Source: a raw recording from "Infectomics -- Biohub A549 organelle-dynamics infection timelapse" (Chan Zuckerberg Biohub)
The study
The archive films live A549 human lung adenocarcinoma cells carrying fluorescent reporters by light-sheet and label-free microscopy, uninfected or infected with a flavivirus. With this marker there are 45 dengue fields (wells A2, A3, B1, B2, B3) and 9 uninfected fields (well A1).

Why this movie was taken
It is one field of well A2, dengue virus at MOI 5, from a systematic collection; it was not chosen for what it shows and may be uneventful. Left panel, fluorescence: green, G3BP1 (cytosolic; gathers in stress granules); magenta, pAL40, a viral infection reporter. From general knowledge, not the record, such sensors are anchored in the endoplasmic reticulum and move into the nucleus once cut by the viral protease. Right panel: label-free phase of the same field, one plane. 67 frames, 30 min apart, from 5 h to 38 h after infection (taking the archive's 'hours post perturbation' as the first frame); 0.227 µm per pixel. The fluorescence is a projection that may not span the whole cell depth, at gamma 0.7 with fixed contrast; the brightest parts can saturate. Bleaching, drift and focus are uncorrected. Fields of one well can overlap.

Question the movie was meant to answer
After dengue virus is added, do the distributions of G3BP1 and the infection reporter, and the cells' shape and number, change, and if so when and in which cells?

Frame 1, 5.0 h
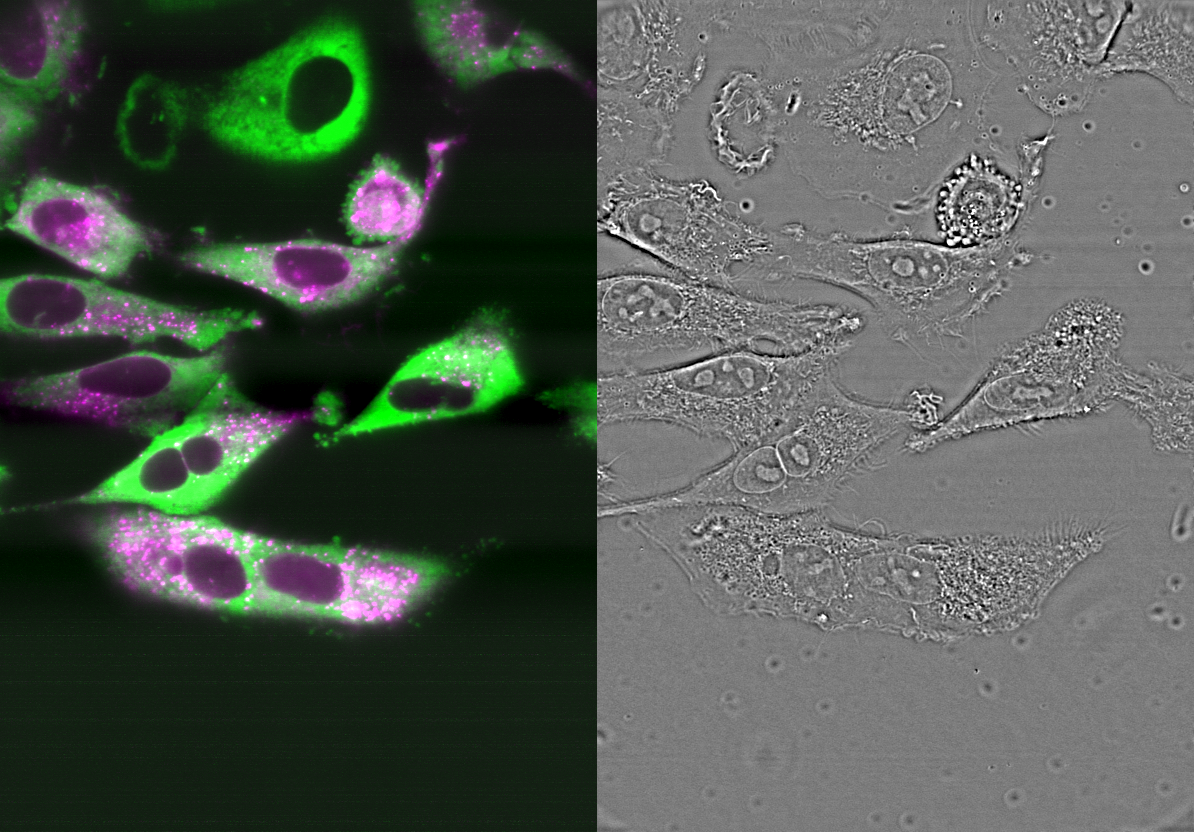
These A549 lung epithelial cells carry two reporters that ask different questions of a dengue infection. G3BP1 is an RNA-binding protein that is normally dispersed in the cytosol; when translation initiation stalls, it condenses with mRNA into stress granules, a response dengue is known from other work to often suppress. The pAL40 sensor, if built as usual, stays on the ER until the viral protease NS2B-NS3 cuts it and its fluorescent part enters the nucleus. Dengue enters by endocytosis, translates its polyprotein at the ER and replicates on remodelled ER membranes, so nuclear sensor would report viral translation rather than entry.

At 5 h the cells look largely pre-response. G3BP1 is smooth through the cytoplasm and excluded from nuclei, with no clear stress granules. The sensor is mostly cytoplasmic, and its bright puncta beside the nuclei are probably aggregates or lysosomal material; the faint nuclear signal is a baseline to compare against. Expression varies: the large G3BP1-bright cell near the top has almost no sensor, so it could not report infection. Most cells are spread, with intact nuclei and nucleoli, and the middle one is clearly binucleate; the two nuclei of the large sensor-rich body below it could belong to one cell or to two closely apposed cells. One sensor-bright cell is rounded with a beaded surface, so it is stressed or simply poorly spread, probably too early to blame on viral replication.

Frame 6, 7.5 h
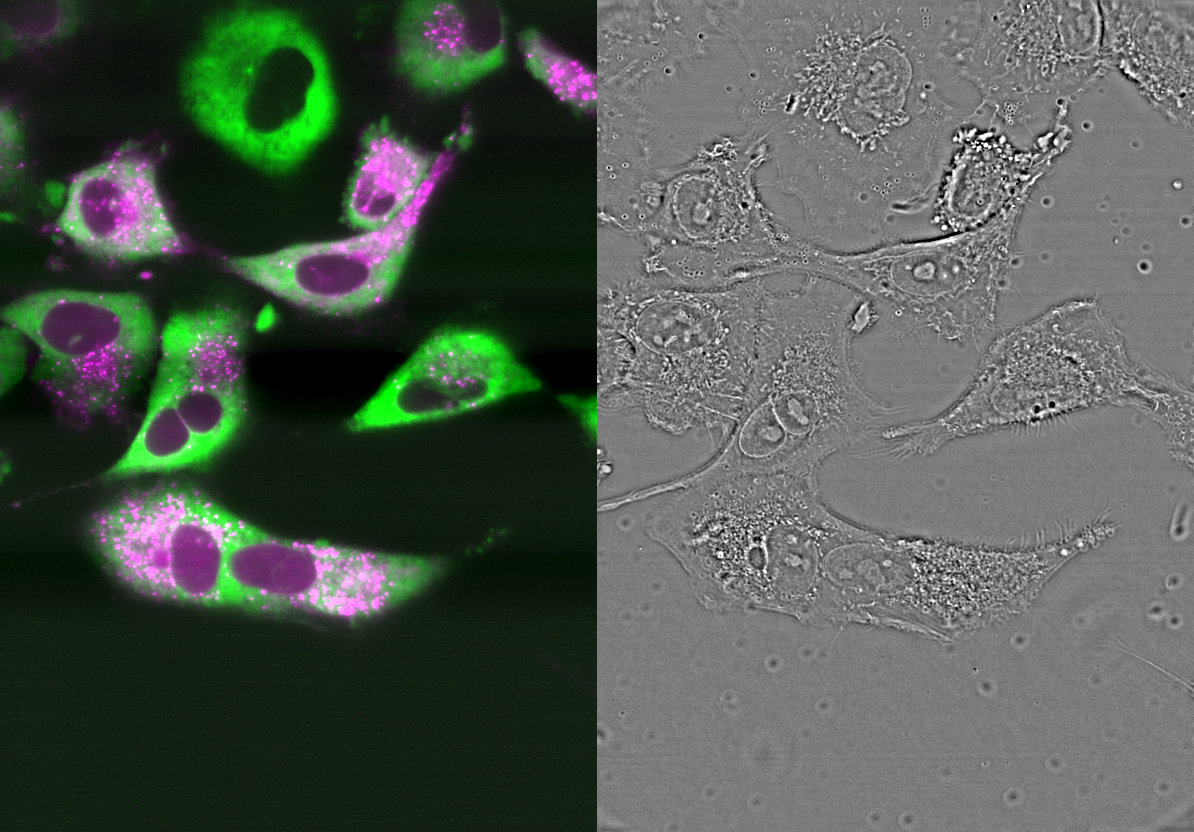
The cells are moving and remodelling their edges, and with one possible exception neither reporter shows a response to infection. The exception is the left of the two adjacent nuclei in the large lower sensor-rich body: its sensor creeps up in every frame and has roughly doubled since 5 h, while the surrounding cytoplasm barely changes and the neighbouring nucleus gains only about a quarter. That would fit the very first protease activity, though the nucleus is still dimmer than its cytoplasm. Elsewhere the sensor gains no clear nuclear signal, and G3BP1 stays dispersed without stress granules. In other cell lines dengue is usually still building up its first viral proteins at this stage, so protease may be too scarce to detect in most cells, though some cells may not be infected.

In the cell left of the binucleate one, the trailing process retracts and the sensor puncta gather beside the nucleus, then swing around it as the cell turns. This fits vesicles or aggregates carried by microtubules and cell-shape change, not sensor cleavage. Its lower neighbour migrates out of the field, so its loss is not death. G3BP1-filled edge folds come and go within one or two frames; these are probably actin ruffles carrying cytosol, and the ring near the large bright cell, gone by 5.5 h, was probably a dorsal ruffle.

The rounded cell elongates and its nucleus becomes distinct, so poor spreading is likelier than dying.

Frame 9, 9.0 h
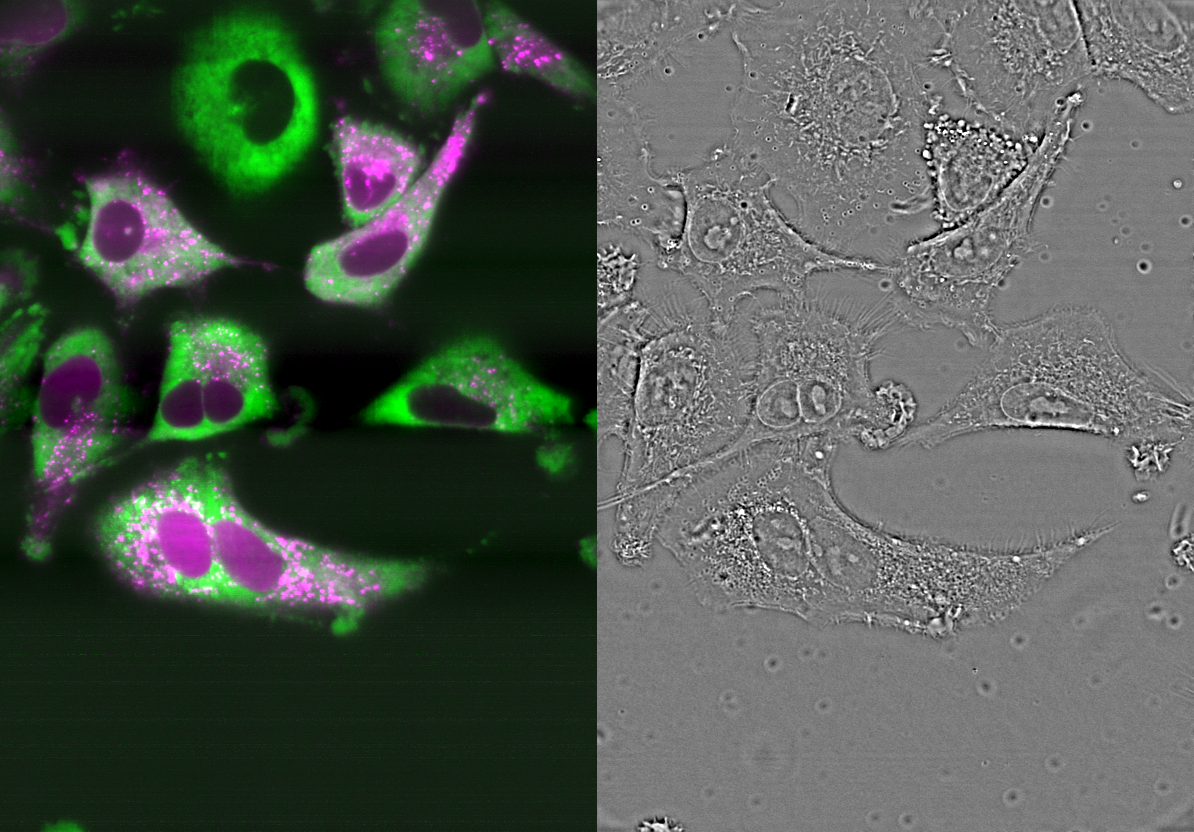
Nuclear sensor in the large lower pair now climbs steeply enough to be a convincing sign of viral protease activity. From 7.5 to 9 h the sensor in the left nucleus nearly doubles, while the right one rises by about half, and G3BP1 stays excluded from both, so the sensor is probably entering nuclei that remain intact. Two nuclei sharing one cytoplasm should fill together; the clear lag of the right one favours two closely apposed cells, although the boundary between them is hard to see. Cleavage of the ER-anchored sensor by NS2B-NS3 is the likely cause. The pair also becomes more compact, so extra thickness could add some signal, and its high sensor expression makes cleavage easier to detect.

The cell left of the middle binucleate one shows a smaller nuclear rise as it narrows, which is not yet convincing. Most other nuclei stay dim, arguing against a field-wide imaging change. G3BP1 forms no clear stress granules, so any viral translation has not triggered visible condensation.

Motility continues: the elongated upper cell withdraws its long process, and G3BP1-filled ruffles curl at several cell edges.

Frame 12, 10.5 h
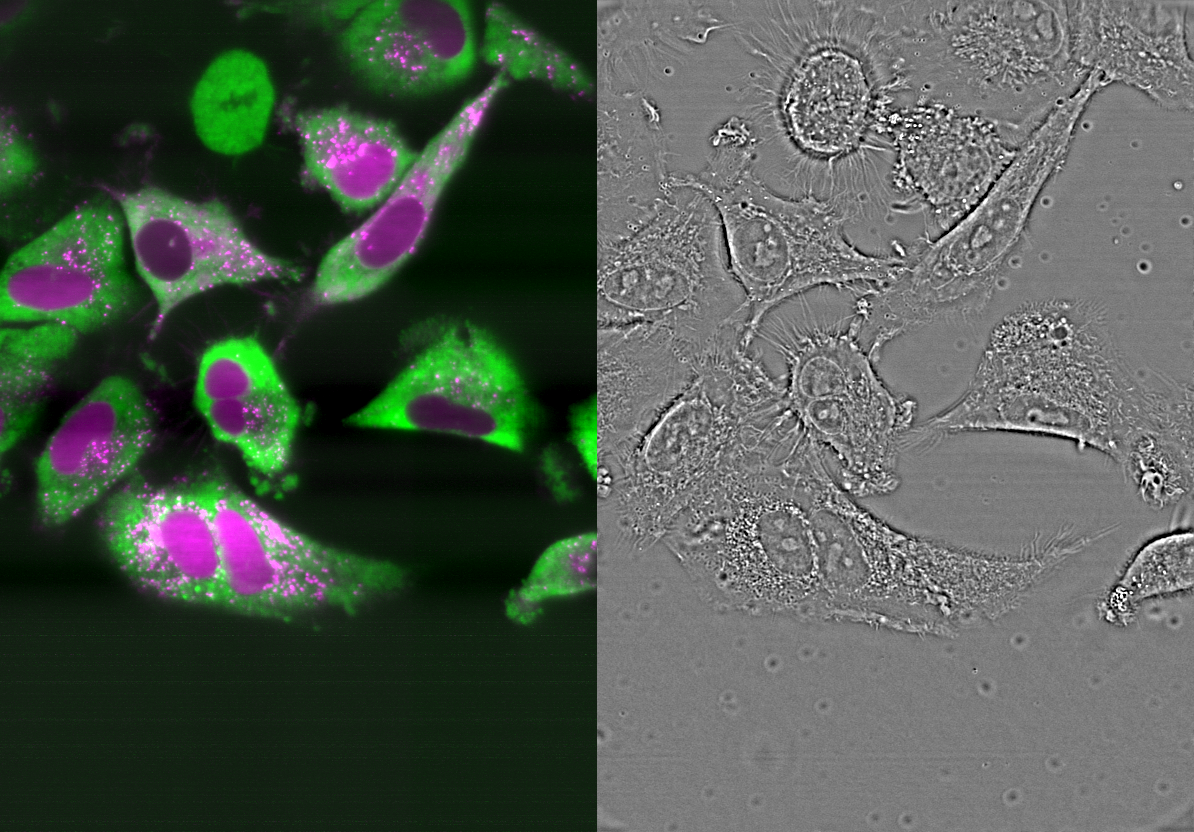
The large G3BP1-bright cell enters mitosis between 10 and 10.5 h. It rounds up, leaving radial retraction fibres, and G3BP1 floods the former nuclear space, as expected once the nuclear envelope breaks down. The slim central bar that still excludes G3BP1 is probably condensed chromosomes near metaphase. With almost no sensor, this cell cannot show whether it is infected, but it is still cycling.

Nuclear sensor has now risen in several interphase cells: it keeps climbing in the lower pair of nuclei, where the right one has caught up, and increases in the elongated cell, its puncta-rich neighbour and the cell at the left edge. G3BP1 remains excluded from these nuclei, so leaky envelopes are unlikely, and spreading protease activity is the best reading. The spread triangular cell, despite ample sensor, keeps a dim nucleus, arguing against uniform drift. The middle binucleate cell brightens only modestly while compacting and turning its nuclei, so thickness may contribute there.

G3BP1 still forms no clear stress granules.

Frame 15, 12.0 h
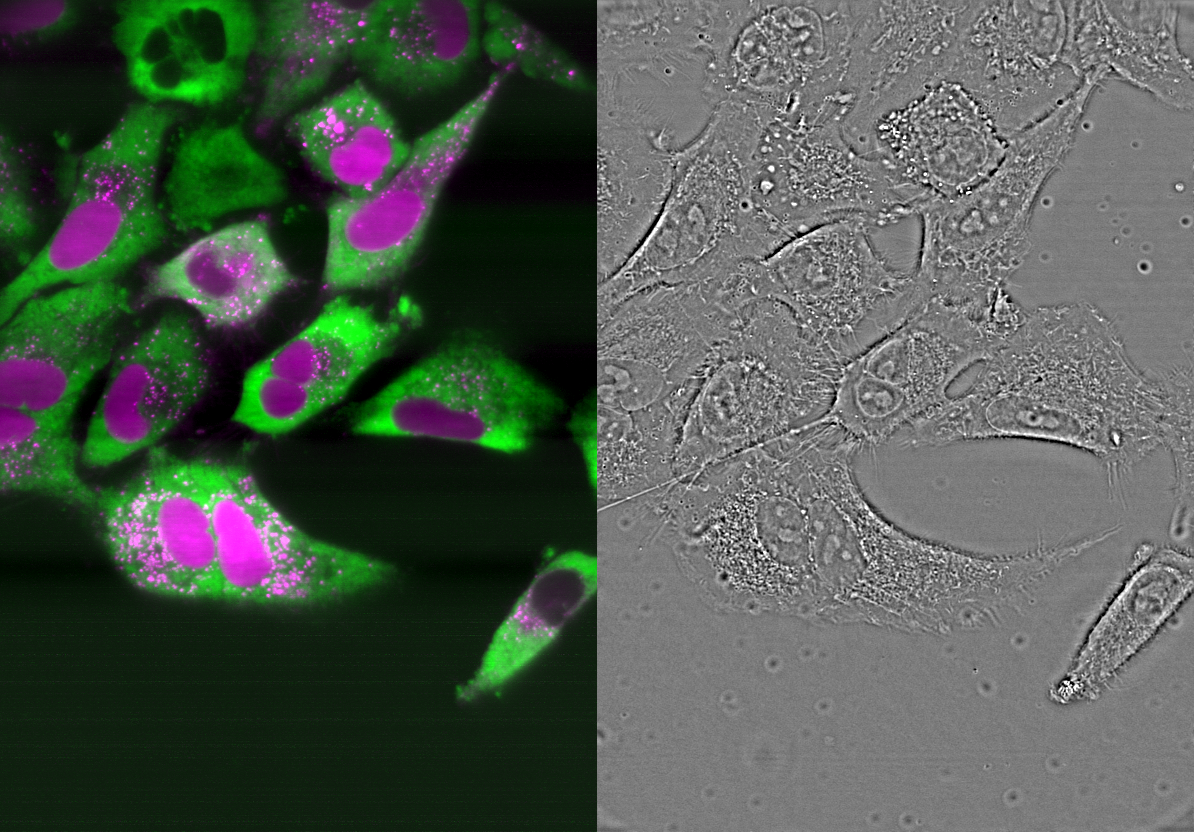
The G3BP1-bright mitotic cell divides between 10.5 and 11 h, but its products look very unequal. Both blebby halves spread again by 11.5 h, and the upper one then shows several separate round compartments that exclude G3BP1, which are probably micronuclei or lobes of a fragmented nucleus. The lower one flattens without a clear nucleus in either panel. The best reading is failed chromosome segregation, leaving one multinucleated daughter and one nearly anucleate cytoplast, although a nucleus outside the imaged depth is possible. Nothing ties this to dengue.

Elsewhere the protease readout probably keeps spreading. Nuclear sensor rises further in the left-edge, elongated and puncta-rich cells, and clearly in the right-hand G3BP1-rich cell. The middle binucleate cell stays brighter even as it elongates again, weakening my thickness explanation. The sensor-rich triangular cell contracts but its nucleus remains comparatively dim, apart from overlapping puncta, and the cell entering at lower right has a dim nucleus too, so the response is still cell-specific. G3BP1 remains free of clear stress granules.

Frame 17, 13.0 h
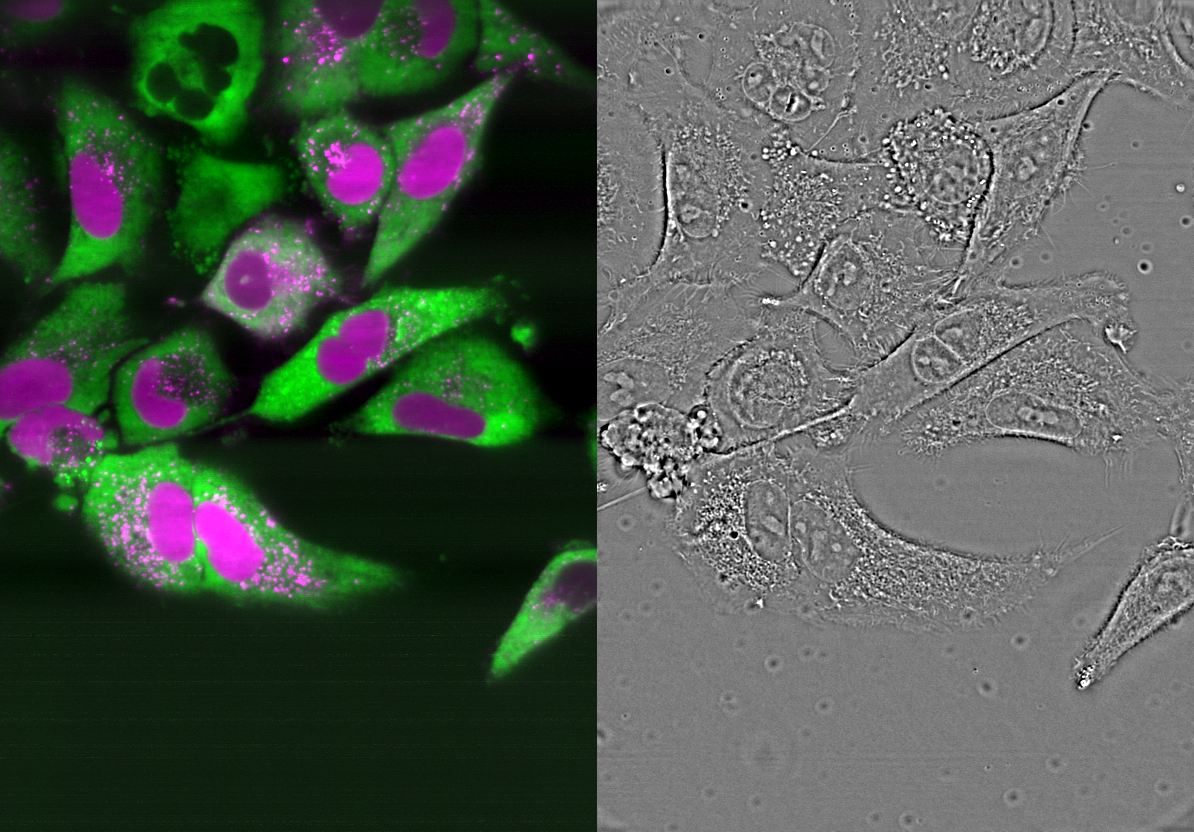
A cell at the left edge dies abruptly. It was still spread at 12.5 h, but by 13 h it has contracted into a cluster of blebs, with G3BP1 depleted from most of its body and retained in some blebs. This fits apoptosis, possibly with cytosol leaking out. Its nucleus carried sensor beforehand, so infection could have contributed, but one death cannot establish that.

A dark seam now separates the lower pair of nuclei, with a matching line in phase. They therefore belong to two neighbouring cells, and their staggered sensor rises are two separate responses.

The division products support failed segregation: one contains several round nuclei with nucleolus-like bodies, while the other still lacks a clear nucleus. G3BP1-filled beads at the latter's edge are probably blebs or shed fragments, not stress granules.

Nuclear sensor otherwise holds or rises slightly. The triangular cell's nucleus has begun to brighten, from a low start, but is still dimmer than those of the elongated and left-edge cells, and no convincing stress granules form.

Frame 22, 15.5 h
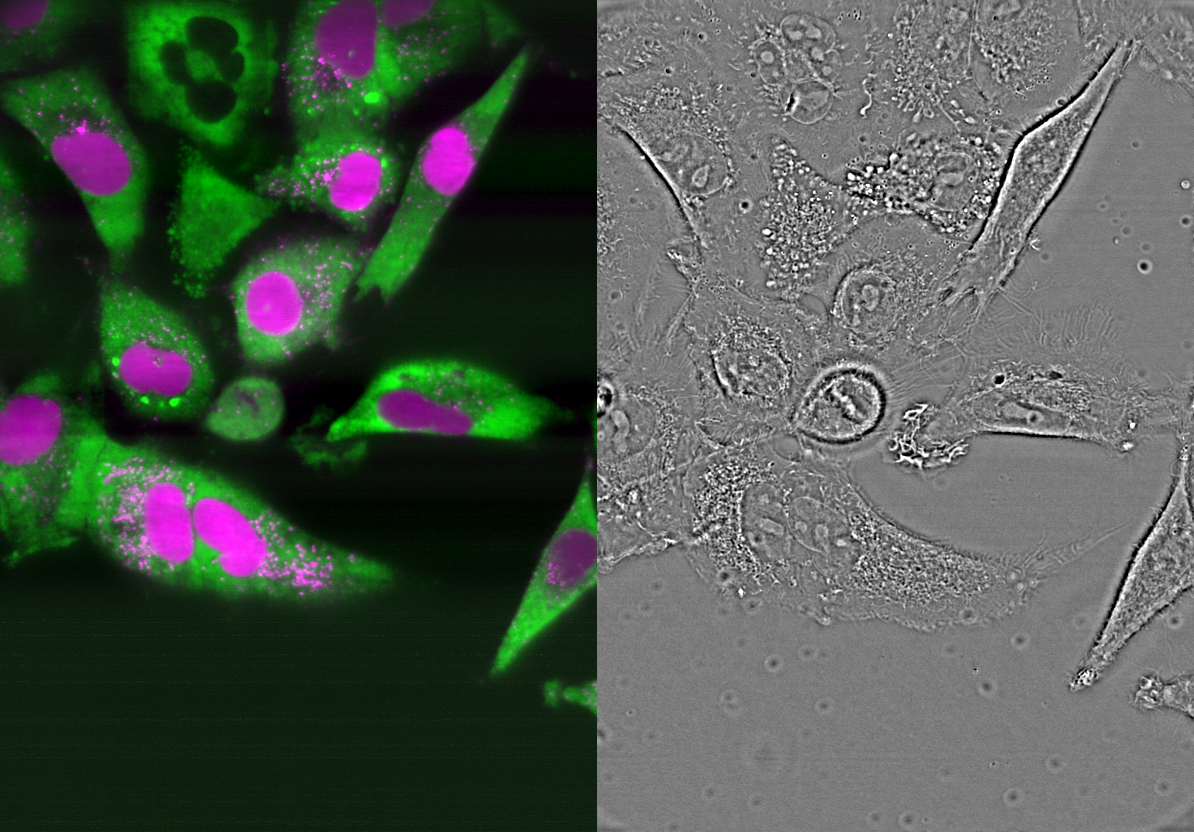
G3BP1 begins to condense in a few cells, the first convincing candidates for stress granules. In the cell below and left of the triangular one, bright foci appear around the nucleus by 14.5 h and persist as fewer, larger bodies. Fewer foci form in the upper central cell from about 14 h, and near the puncta-rich cell's nucleus by 15.5 h. All three carry nuclear sensor, so viral RNA activating PKR and stalling initiation is a plausible cause. The strongly sensor-positive lower pair lacks such foci, so sensor level alone does not predict condensation.

The triangular cell no longer stays dim: its nuclear sensor climbs steadily while G3BP1 remains excluded, supporting delayed protease activity.

The middle binucleate cell enters mitosis. At 15 h its nuclei lose sensor to the cytoplasm but still exclude G3BP1, probably as their pores become leaky; by 15.5 h it is rounded around a chromosome-like bar. This sensor loss reflects nuclear breakdown, not clearance of infection.

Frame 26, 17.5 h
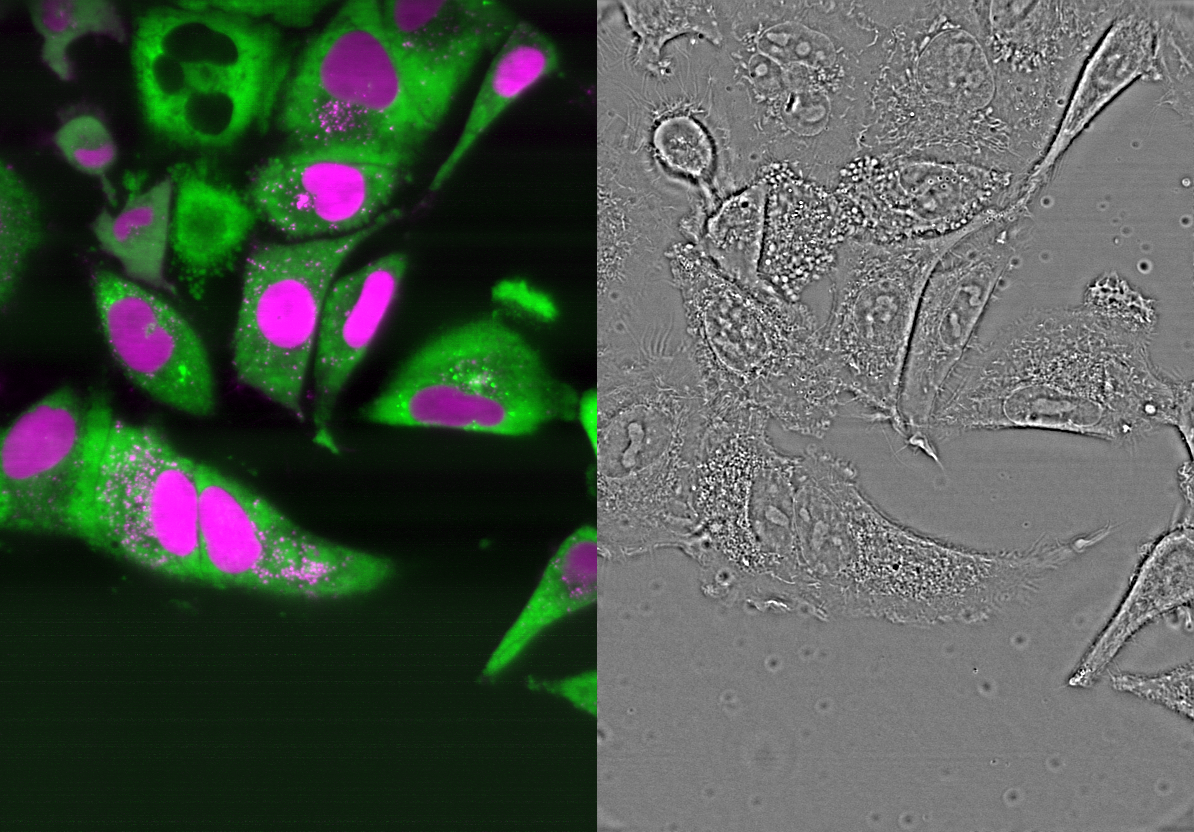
Cells with strong nuclear sensor are still completing mitosis, so any infection they carry has not yet stopped their cycle. The elongated cell rounds up by 16 h, spilling sensor through the cell, and has divided by 16.5 h. Both daughters then spread and regain bright, compact nuclei that exclude G3BP1; one settles beside the triangular cell, which stays spread with a nucleus that keeps brightening. The cell at the left edge near the multinucleate one rounds at 17 h and has two daughters by 17.5 h. Such rapid refilling is probably import of sensor released before division, not a burst of new cleavage, and supports a soluble nuclear fragment. The earlier mitotic cell disappears by 16 h without visible daughters; it probably detached, as rounded cells adhere weakly, so its outcome is unknown.

The G3BP1 condensates prove transient. The lower-left cell loses its large bodies between 15.5 and 16.5 h, keeping only small foci, while those in the upper central and puncta-rich cells disappear. Small foci emerge in the right-hand G3BP1-rich cell by 17 h. Asynchronous assembly and dissolution would fit brief stalls in translation followed by recovery or viral suppression, which these reporters cannot distinguish.

